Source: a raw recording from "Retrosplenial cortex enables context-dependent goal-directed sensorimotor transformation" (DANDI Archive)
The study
Thirsty head-fixed mice learn to lick for water within 1 s of a 3 ms deflection of one whisker, but only during one of two background noises, which alternate every 20 trials; licking after a 10 ms tone is always rewarded. The authors ask how context changes the flow of cortical activity from sensation to movement.

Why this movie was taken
It is one of many recordings, here a calcium-insensitive control. Awake female mouse PB193, left dorsal cortex imaged through the cleared skull; single cells are not resolved. The marker is GFP (line inferred), so brightness changes reflect blood, movement or stray light, not calcium. One panel shows dF/F minus each pixel's 25th percentile in the clip, from -3.4% (black) to +4.9% (white), without haemodynamic, motion or bleaching correction. 200 frames, 0-29.85 s; each averages 15 raw frames taken at 100 Hz (0.15 s), lightly smoothed and enlarged 2x; pixels 27.8 µm. Stated orientation: anterior right, lateral up, midline along the bottom, top right outside the brain; the picture may be rotated or mirrored. Brown noise, whisker not rewarded. Whisker deflections: 2.9 s (first lick ~3.4 s, no water), 10.0 s (no lick response), 18.6 s (lick ~19.2 s, no water). Tone: 29.1 s (lick ~29.7 s, water). Other movements are not listed.

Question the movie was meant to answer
Without a calcium signal, does brightness change around stimuli, licks or at other times, and if so where and when?

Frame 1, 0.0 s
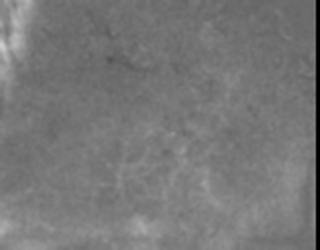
The dorsal cortex of this awake mouse is a sheet of neurons, glia and blood vessels, and here its cells carry GFP, whose fluorescence does not follow calcium. Haemoglobin in the overlying and penetrating vessels absorbs both the excitation light and the GFP emission. In awake cortex generally, active neurons and glia relax arterioles within about a second, and the added blood dims fluorescence over the following seconds; arousal and movement also change vessel calibre across wide areas. The three whisker deflections, the tone and the licks will therefore test how much of a "response" blood and motion can produce alone.

At 0.0 s, before any listed stimulus, the cortex averages about 0.5% above its reference. Because the reference is each point's low range, this is an ordinary resting level rather than an unusually blood-rich one. Fine branching lines toward the midline are slightly brighter and a lateral one is darker; these are probably vessels whose calibre or position differs a little from reference. Medial tissue is mildly brighter, up to about 1.5% beside the midline, perhaps holding less blood. The streaked bright posterior-lateral corner, at the edge of the view, looks more like shifting tissue or stray light than cortical physiology. One frame cannot separate these.

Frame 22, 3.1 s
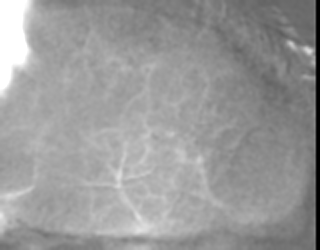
The cortex brightens in two steps around the first whisker deflection, without any calcium signal, and the mouse's own movement or a brief fall in blood volume is likelier than sensory drive. Until 2.3 s the tissue only drifts. Then, half a second before the deflection, the whole cortex jumps from about 0.5% to 1.3% above reference, with the arterial branches standing out bright, and partly subsides. At 3.1 s, 0.2 s after the deflection and before the first listed lick, it rises again to about 1.7%. A good part of what looks evoked was therefore already under way.

Arteriole dilation is slower and would dim GFP, so it cannot explain either rise. The second step alone carries mechanical signs: the medial vessel tree stands out sharply, a dark line forms along the midline, streaks appear near the anterior-lateral edge and the posterior-lateral corner saturates, which together suggest that the brain shifted under the skull, perhaps as the mouse braced or whisked. In other awake mice, GFP in visual cortex also rises by about 1% at locomotion onset (PMC12119086). No focal whisker-cortex patch stands out: whisker cortex, at about 1.8%, rises no more than tongue and jaw cortex.

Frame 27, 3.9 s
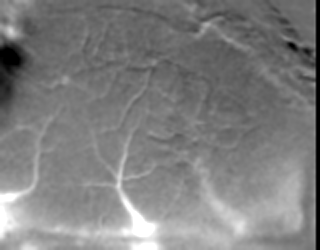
Two processes now separate: the cortical parenchyma loses most of its brightening while the large medial vessels keep gaining. Tissue falls from about 1.5-2% to roughly 0.5% above reference, starting by 3.3 s, before the first lick (~3.4 s). Brain position or blood volume may be relaxing, with early arteriole dilation possibly contributing, though no clear dip below reference has appeared.

The trunks widening toward the midline, probably bridging veins that drain into the sagittal sinus, brighten steadily until the largest saturates near 5%. Spatially uniform stray light, considered earlier, fits poorly with this opposite course. The veins may hold less blood, perhaps squeezed as posture or intracranial pressure changes, or may have shifted in depth.

Just after the lick, by 3.6 s, lateral and central vessels acquire paired bright and dark edges, the signature of sideways brain displacement. Between 3.8 and 3.9 s the posterior-lateral corner flips from saturated to dark, probably movement of tissue at the edge. None of this forms a focal whisker-cortex response.

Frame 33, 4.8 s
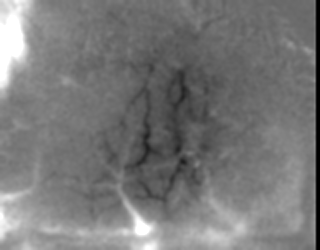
Pial arteries over the central to medial cortex are now probably dilating, the first change here that fits a vascular response rather than movement. A branching network, faint at 4.2 s, darkens steadily until by 4.8 s its branches average about 1-1.5% below reference, with the darkest segment near 2.4%. The tissue around it falls from about 1% above reference at 4.2 s to just below it. Wider arteries hold more haemoglobin and absorb more GFP light. Their looping cross-connections suit pial arterioles, and they run separately from the bright presumed veins. Sideways brain displacement recurs, with paired vessel edges sharp at 4.1 s and partly back at 4.5 s, but the network keeps darkening as those edges come and go.

Onset by about 1.0-1.3 s after the deflection and 0.5-0.8 s after the first lick fits neurovascular coupling to either, or arousal-driven dilation. Branches near tongue and jaw somatosensory cortex and more medial ones darken together, and one trial cannot identify the trigger.

The presumed veins fade, especially their finer tributaries by 4.8 s, perhaps refilling or returning to position. The posterior-lateral corner keeps flipping between extremes, too fast for blood volume.

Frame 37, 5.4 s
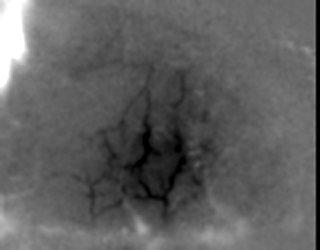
Dilation of the pial arterial network reaches its maximum and fills the tissue it supplies. The medial segments deepen in every frame, the darkest touching the -3.4% display floor from 5.1 s, and finer branches posterior to them emerge. The parenchyma enclosed by the loops falls to about 2% below reference by 5.4 s, probably as penetrating arterioles and capillaries take on blood, although light scattered from the surface arteries could contribute.

The arteries stand out most around 5.25 s, lateral and medial branches within about 0.15 s of each other, so they dilate nearly together; what concentrates medially is the tissue response. Tissue is about 2.5% below reference over the medial loop, 1.2% at tongue and jaw somatosensory cortex and only 0.7% at whisker cortex. By the listed positions, the medial patch lies between the whisker, jaw and retrosplenial areas, probably in limb sensorimotor cortex. In other head-fixed mice, locomotion raises blood volume in forelimb and hindlimb somatosensory cortex but not frontal cortex (PMC6893036), so limb or posture-related activity is a plausible driver, alongside licking and arousal.

Streaks at the anterior-lateral edge mark brain movement at 5.0-5.1 s and then vanish, yet the darkening continues. The presumed veins lose most of their excess brightness, consistent with refilling or repositioning.

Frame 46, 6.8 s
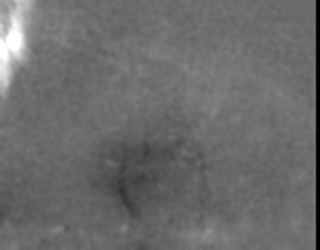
The pial arteries are now probably constricting back toward baseline, ending a brief dilation. The medial arterial loop is darkest near 5.4 s, about 2.5 s after the deflection and 2 s after the first lick. It thins and fades slowly until 6.0 s, then quickly, leaving one faint segment by 6.6 s. That time course resembles brief neurovascular responses in other awake-mouse work, though the trigger remains unidentified.

The parenchyma lags: tissue inside the loop stays dark, or deepens slightly, through 5.8 s while the arteries around it already narrow. At 6.8 s it remains slightly below reference, as expected if capillaries and small vessels empty after their feeding arteries.

The presumed veins brighten briefly at 5.8 s, then lose their contrast. By 6.8 s a segment along the course of one medial trunk is dark, possibly from late venous filling. Its abrupt appearance, with new streaks in the posterior-lateral corner, makes brain displacement at least as likely.

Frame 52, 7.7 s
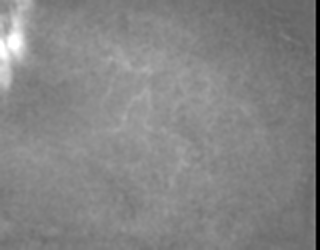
The cortex is emptying of the extra blood: the medial parenchyma lightens steadily and its dark patch is nearly gone by 7.5 s, as expected when small vessels drain after their arteries have narrowed. From about 7.0 s the arterial network turns from dark to slightly brighter than the surrounding tissue, lateral branches a few tenths of a second before the medial loop; by 7.7 s the two are nearly equal in contrast, although the lateral branches are easier to see because tissue there is already brighter. These are probably pial arteries constricting further. Because the reference is a low percentile, this brightness may mean a return to usual calibre rather than an undershoot.

The dark segment along the medial trunk fades by 7.2 s, returns at 7.4 s and fades again, which argues against the slow late venous filling I suggested; brain displacement or brief changes in venous pressure, perhaps with breathing, fit better.

From 7.5 to 7.7 s, most of the cortex jumps from about 0.4% to 1% above reference, with no listed stimulus or lick. This step is too abrupt for vascular recovery alone, so unlisted movement or a rapid fall in blood volume probably contributes.

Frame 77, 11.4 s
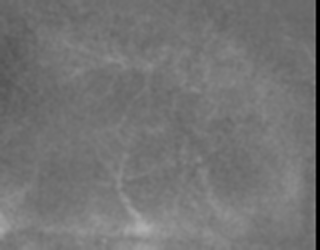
The arteries reach their narrowest state so far, and then a second brain movement follows the unlicked whisker deflection. The 7.7 s brightening has gone by 8.0 s, so it was a flicker. Lateral and medial branches then stay bright together, most strongly near 9.0 s, while tissue brightness moves medially: the loop's parenchyma reaches about 1.8% at 8.7 s, falling to 0.8% by 9.6 s. The low reference leaves a true undershoot unproven.

At 10.2 s, 0.2 s after the deflection, the presumed veins jump to nearly 4% above reference beside the midline, with paired vessel edges and streaks at the anterior-lateral edge. Licking is therefore not needed for this pattern; a startle, whisking or bracing could produce it. Unlike in the first trial, where the veins stayed above 3% for about 1.6 s, they exceed that level in a single frame and are mostly back by 10.8 s. The posterior-lateral corner no longer saturates, as if the brain settled in a new position.

No dark arterial network appears by 11.4 s. The medial arteries only lose their extra brightness, a change about a third as large as in the first trial, partly during the displacement itself. A small dilation is possible, but the shorter movement is as notable as the missing lick.

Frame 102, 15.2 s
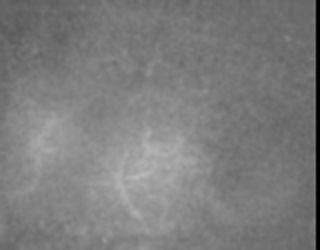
The cortex's arteries now probably narrow and empty nearby tissue of blood, with no listed stimulus or lick. Between 12.0 and 12.5 s most tissue brightens, from about 0.3% to 1.2% above reference, and branches of the presumed pial arterial network stand out, the lateral ones most. Anterior cortex then falls back by 13.8 s, while two diffuse patches stay bright: one around the medial loop that dilated at 5.4 s, the other posterior. The whole cortex rises again at 14.1 s, and both patches persist at 15.2 s. Spontaneous vasomotion could do this, as in other awake mice, or a delayed reaction to the 10.0 s movement; the abrupt rises suggest that movement or a pressure change contributes.

At 12.6 s, 2.6 s after the unlicked deflection, the medial arteries are bright, not dark as at the same delay in the first trial. This weakens whisker input alone as the earlier trigger and favours licking, movement or arousal, though two trials cannot decide.

The presumed medial vein does not hold one state. It is faint at 12.5 s, bright at 12.9 s, fainter at 13.2 s, bright at 13.5 s, nearly lost at 13.8 s and bright again by 14.6 s. Repeats about 0.6 s apart suggest rhythmic pressure or displacement, perhaps breathing.

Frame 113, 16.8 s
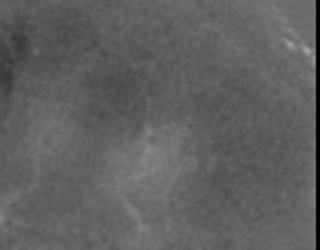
A brief jolt of brain and veins at 16.7 s, with no listed stimulus or lick, reproduces the fast pattern that followed the deflections. At 16.5 s the anterior-lateral edge streaks and the posterior-lateral corner brightens; 0.15 s later the medial trunks brighten sharply, tissue beside the midline reaches about 3.6% above reference and the corner turns dark; by 16.8 s the veins have nearly faded. Size and shape match the 10.2 s event, so neither whisker input nor a listed lick is needed. A posture change or other unrecorded movement is likely.

Before it, the cortex fluctuates rather than declining smoothly: tissue is near 1% above reference at 15.8 s, about 0.2% at 16.1 s and 0.5% at 16.4 s. After the jolt most tissue drops at once to about 0.3% below reference. These steps are too fast for arteriole tone alone, so little of the dimming can be read as gradual refilling. The posterior patch nearly disappears, while tissue around the medial loop fades but stays brightest.

The presumed medial vein keeps brightening and fading between 15.3 and 16.4 s, roughly every 0.5 s, in step with the other trunks. That fits venous pressure or displacement with breathing, though sampling at 0.15 s could also turn the faster heartbeat into such a beat.

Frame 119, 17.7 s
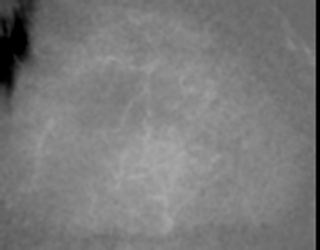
The cortex shifts to a new position while its lateral pial arteries probably narrow, again with no listed stimulus or lick. The posterior-lateral corner darkens first, from 16.8 to 17.1 s, and stays black, suggesting a held displacement rather than a passing jolt. The lateral arterial branches sharpen by 17.0 s while the tissue is still dim.

Most parenchyma then rises from slightly below to roughly 1% above reference, mainly between 17.1 and 17.2 s, with a partial dip at 17.6 s. Arterial narrowing may contribute, but this step is too abrupt for it alone; movement or a rapid fall in blood volume is likelier. The area outside the brain hardly changes, which argues against stray light.

The presumed medial vein fades, turns dark at 17.4 s and vanishes by 17.6 s. Vein and corner thus change opposite to the brightening at 3.1 s, perhaps because the brain moved differently or venous pressure rose. Tissue can therefore brighten under more than one mechanical state, before the next whisker deflection.

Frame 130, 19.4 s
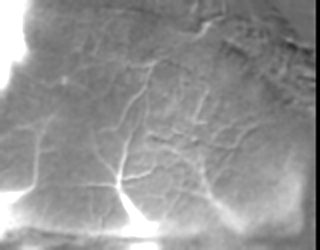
The mouse's third whisker deflection (18.6 s) is followed by a mechanical response and then a venous one, again without calcium. Until 18.6 s the cortex fluctuates between about 0.6 and 1% above reference and the posterior-lateral corner stays black, supporting a held displacement. By 18.8 s the corner reverses, the anterior-lateral edge streaks and fine vessels sharpen. At 18.9 s, still before the lick (~19.2 s), the corner saturates and vessels show paired edges, so the brain has already moved, yet the tissue beside the midline darkens and the medial trunk is only outlined.

The large presumed veins follow about 0.3-0.5 s behind the corner, as licking begins: the midline tissue climbs from about 0.4% at 19.1 s to 2.8% at 19.2 s and 4.9% at 19.4 s, where the main trunk saturates, while most parenchyma changes little. As in the first trial, this separate course argues against uniform stray light. Movement of the brain and brightening of the veins are thus distinguishable steps. In other mice, the large veins draining to the sagittal sinus lose haemoglobin early at locomotion onset, before the arteries gain it (PMC11931294); licking or bracing may do the same here, though a change in vein depth is not excluded. No focal whisker-cortex patch appears.

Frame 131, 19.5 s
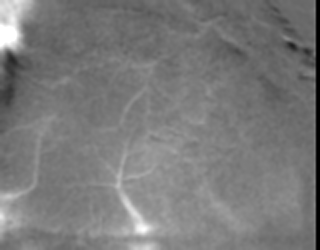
The brain is partly springing back from the jolt around the third deflection, within a single 0.15 s step and about 0.3 s after the first lick. The main medial trunk drops out of saturation and looks narrower, though it and its nearest tributaries stay bright. The more anterior trunk, the finer vessels and the tissue beside the midline lose most of their excess, and the parenchyma settles to within about 0.5% of reference.

The saturated posterior-lateral corner shrinks at the same moment, leaving a dark band along its lower part, while many anterior-lateral streaks weaken. Arterial smooth muscle cannot act this fast, so shared recoil of brain position is likeliest; a passive rebound of venous pressure could add to it. The mouse may be between licks or posture adjustments, but later licks are not listed, and frames this long could blur a lick rhythm. No arterial dilation is evident yet, which is expected so soon after the deflection.

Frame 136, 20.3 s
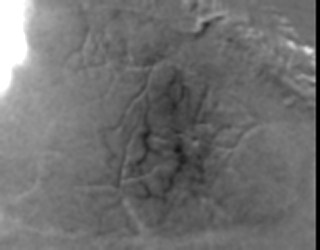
The pial arteries over central to medial cortex are probably dilating again, repeating the first trial's vascular response. Dark branches emerge by 20.0 s and deepen until by 20.3 s they average about 1.3% below reference, with the darkest segment near 2.7%, and the tissue between them dims, including a patch farther lateral. Paired vessel edges show that the brain is also displaced at 20.0 and 20.3 s, but the network darkens even as those edges soften at 20.1 s, so motion alone is unlikely.

The network is clear about 1.4 s after the deflection and 0.8 s after the lick, close to the first trial. The response has now followed both licked deflections but not the unlicked one, nor the brief unlisted jolt at 16.7 s. That favours licking, or the longer bout of movement and arousal that comes with it, over whisker input alone.

The recoil at 19.5 s was only a lull: the presumed veins saturate again at 19.6 s, then fade by 20.3 s. The posterior-lateral corner brightens mainly as they fade, so brain displacement and venous state do not simply follow one another, which leaves room for venous pressure changes.

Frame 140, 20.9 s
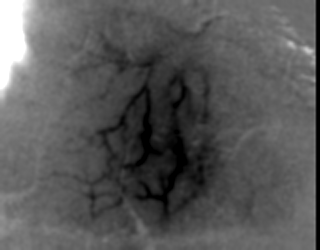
The pial arteries are probably dilating more strongly and more widely than in the first trial. Both medial branches stand out more strongly from the surrounding tissue until they reach the display floor by 20.7 s, and look thicker by 20.9 s, though clipping at the floor exaggerates their width. Finer posterior and lateral branches follow, and the enclosed parenchyma falls to roughly 2% below reference as it probably takes on blood. At 20.9 s, 2.3 s after the deflection and 1.7 s after the lick, the darkening is still spreading.

A separate, faster venous event crosses this dilation. The medial trunks, the tissue beside the midline and the anterior-medial cortex brighten abruptly at 20.4 s, and the largest trunk saturates, but nearly all of it is gone by 20.7 s. The arterial zone itself lightens by about 0.7% at 20.4 s, yet its contrast with the tissue keeps growing, so the dilation continues beneath the widespread brightening. The posterior-lateral corner stays saturated meanwhile, so the veins can change without it. Brief squeezing of superficial veins, as the mouse braces or licks, is plausible; neither is recorded here.

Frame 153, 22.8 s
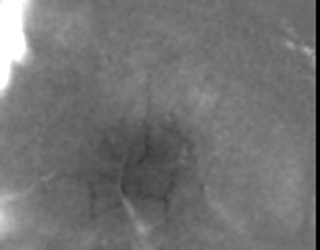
The pial arterial dilation peaks and then rapidly reverses, carrying the largest blood-volume rise so far into the medial cortex. By 21.5 s, 2.9 s after the deflection and 2.3 s after the lick, the arteries and the parenchyma between them merge at or below the -3.4% floor, which hides the true peak. Surrounding cortex dims far more than in the first trial: whisker cortex and tongue and jaw cortex both fall to roughly 2.3% below reference.

Lateral and anterior cortex lightens first, by 21.9 s; by 22.2 s the medial arteries are narrow again, and at 22.8 s a faint, diffuse dark patch outlasts them. As in the first trial, small medial vessels probably empty last. The clipped floor prevents a fair comparison of when lateral and medial arteries began to narrow. A cortex-wide brightening of 0.8% in one step at 22.2 s accompanies this quick recovery, so movement or a pressure change contributes.

The presumed medial vein and its tributaries darken from about 21.8 s and most clearly at 22.5 s, soon after the arterial peak. A darkening that builds over 0.7 s and follows the peak makes late venous filling a possibility. By 22.8 s the vein is abruptly bright again while the anterior-lateral edge streaks, suggesting displacement or squeezing.

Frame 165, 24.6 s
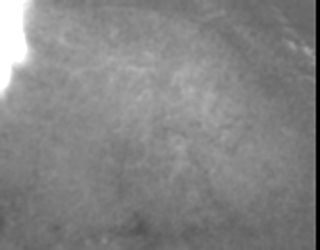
The cortex is draining the blood it took on after the third deflection, and its veins now probably carry that blood away. Recovery first stalls: at 23.1 s nearly the whole cortex dims, with paired vessel edges, so movement contributes. The medial patch then lightens from 23.4 to 24.3 s, after its arteries have narrowed.

The main medial trunk turns from bright to dark by 23.4 s. More anterior and posterior presumed veins are also dark by 23.6 s. All remain darker than their surroundings through 24.5 s, with a dark spot near the midline, but the darkness waxes and wanes together in every trunk about every 0.6 s, weak at 23.9 s and strong again at 24.2 s. A shared dark phase lasting more than a second, while the posterior-lateral corner stays saturated, supports late venous filling better than the brief dark phases at 6.8 and 7.4 s. The beat riding on it suggests breathing-related pressure, or an undersampled heartbeat.

Between 24.3 and 24.6 s, most parenchyma jumps to roughly 1% above reference and fine lateral branches brighten, resembling 7.7 s. Arteries may be narrowing, but unlisted movement or a rapid blood-volume fall better explains the step.

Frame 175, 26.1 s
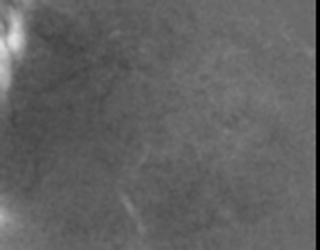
The cortex completes its arterial recovery from the third trial, then shifts to another mechanical or blood-pressure state, with no listed stimulus or lick. By 25.2-25.4 s lateral and medial arterial branches are both at their brightest, so they complete the narrowing together, at least back to resting calibre; lateral tissue, however, has been the brighter since 24.6 s, and the medial tissue only now regains the cortical average. The loop stays visible as the surrounding tissue dims at 25.6 s and is almost gone by 26.1 s.

From 25.4 to 26.1 s, most parenchyma falls from about 1.3% above reference to slightly below it. This takes about 0.7 s, so its speed alone does not exclude arterial dilation. It begins, however, as the medial vein flips from dark to bright and the anterior-lateral edge streaks, and no dark arterial network appears, so movement or a pressure-driven shift of blood is likelier. Posterior cortex reaches about 1% below, and the posterior-lateral corner loses saturation by 26.1 s.

Until that flip the vein stays darker than its surroundings, with peaks of darkness at 24.9 s and between lighter moments, so the dark phase spans about 2 s from 23.4 s. That suits late venous filling, although its abrupt end points to movement or squeezing.

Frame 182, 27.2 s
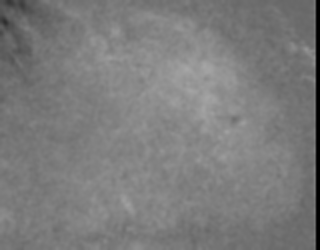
The cortex switches back to a brighter, blood-poorer or displaced state, with no listed stimulus or lick. A diffuse anterior-lateral to central patch, close to tongue and jaw somatosensory cortex, begins lightening by 26.3-26.4 s. Most parenchyma then rises from as much as 0.8% below reference to near or above it at 26.6 s, with the patch about 1.3% above. The rise partly reverses at 26.9 s and returns at 27.2 s, when posterior and medial tissue catches up. The area outside the brain barely changes, which again argues against uniform stray light. No arterial network stands out, so these steps are probably movement or rapid pressure-driven changes in blood volume rather than arterial constriction.

The posterior-lateral corner fades from 26.1 s and turns dark by 26.9 s, so the brain may shift too. This resembles 17.2 s, but tissue also brightened at 24.6 s with that corner saturated. The medial vein loses contrast and partly returns by 27.0 s.

Posterior cortex recovers from its low point at 26.2 s within about 0.3 s, too quickly for draining of newly filled small vessels to be the main cause.

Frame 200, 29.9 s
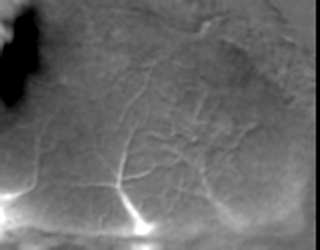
The mouse's tone trial (29.1 s) is followed by the same mechanical and then venous response as the licked whisker trials, so neither whisker input nor a calcium signal is needed. From 29.3 s streaks grow at the anterior-lateral edge, and by 29.4 s, before the lick (~29.7 s), paired vessel edges and a dark midline show that the brain has moved. The veins follow: tissue beside the midline rises from about zero at 29.4 s to 1.1% at 29.6 s and 3.6% at 29.7 s, as the lick begins, and the largest trunk saturates while parenchyma stays near reference. The posterior-lateral corner flips from saturated to black at 29.9 s, as after the first lick. Bracing or licking may squeeze or displace the veins; any arterial dilation would come after the clip ends.

Before the tone, the cortex brightens gradually until 28.1 s, most over tongue and jaw somatosensory cortex at about 2.7% above reference, with lateral arterial branches standing out. It then dims by 28.5 s; the lateral branches fade by 28.9 s, while the medial loop stays bright slightly longer. Spontaneous vasomotion could do this, though the corner's brightening at 28.1-28.2 s implicates movement too. Anterior dimming and faint dark branches are present at 28.9 s, so the tone did not start them.

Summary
The cortex's GFP does not follow calcium, so its brightness reflects how much light blood absorbs and how the brain sits under the skull. Two kinds of response recur. In the fast one, vessel edges pair, the brain's margins streak and presumed medial veins brighten by about 4-5%, sometimes to saturation. It follows all three deflections and the tone within about a second (3.1-3.9, 10.2, 19.4, 29.9 s), but also occurs with no listed event (16.7 s). In the licked whisker trials the veins stay bright, with interruptions, for about 1.5 s; without a lick they exceed 3% in only one 0.15 s frame (10.2, 16.7 s). Bracing or licking probably displaces the brain or squeezes these veins.

The slow one follows the two licked deflections. Presumed pial arteries over central to medial cortex darken from about 4.0-4.2 s and 19.9 s, probably dilating. They are darkest near 5.3 and 21.6 s, with surrounding parenchyma dimming too, then recover by about 7 and 23.4 s; medial tissue recovers last. After the unlicked deflection the arteries change at most about a third as much and never turn clearly dark. Between trials, parenchyma also steps by about 0.5-1% without listed events (2.4, 7.7, 12.3, 17.2, 24.6-27.2 s), and the medial veins wax and wane together about every 0.6 s, perhaps with breathing.

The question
Yes, brightness changes without a calcium signal, clearly in both time and place. Around stimuli and licks, tissue and veins change within about 0.2-0.8 s; tissue near the midline approaches the +4.9% display limit. In the third and tone trials the brain moves first and the veins brighten as licking begins. Arteries and central-medial tissue darken about 1.3-3 s after licked deflections, to at least -3.4%. In the first trial the darkening centres medial to tongue and jaw cortex, probably on limb sensorimotor cortex, rather than on whisker cortex. Changes away from listed events are widespread, and the cortex had already brightened by 0.8% half a second before the first deflection. No focal whisker-cortex patch stands out.

The causes are answered only partly. Stimulus, lick and movement overlap, only one deflection was unlicked, body movement is unlisted, and the clip ends before any dilation after the tone could appear.

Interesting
1. Presumed bridging veins brighten while parenchyma changes little (3.9, 19.4, 29.9 s). In other mice, large veins draining to the sagittal sinus lose haemoglobin early at locomotion onset, before arteries gain it (PMC11931294), so a true loss of venous blood is plausible; a shift in depth is not excluded. I am confident in the events, moderately sure of the venous explanation. Two-photon imaging of vein diameter and depth, with body video and intracranial pressure, could separate these.

2. Arterial dilation follows the long venous and movement episodes but not the brief ones, so the length of the bout may matter as much as the lick. Another recording of this mouse shows a long venous episode followed by arterial darkening with no listed stimulus or lick nearby. In head-fixed mice, locomotion raises blood volume in limb somatosensory cortex (PMC6893036), which suits the medial location here. Confidence is moderate for movement or licking over whisker input, low for which. Many trials sorted by lick, limb and face movement, ideally with reflectance imaging of haemoglobin, would test it.

3. Lateral tissue regains its brightness before medial tissue after both dilations, by about half a second in the first trial and nearly two in the third, while the arteries return nearly together. Medial small vessels may empty more slowly, or the drive there may last longer. Confidence is low to moderate because the second peak is clipped and movement overlaps; faster imaging with a wider display range and arterial line scans would test it.

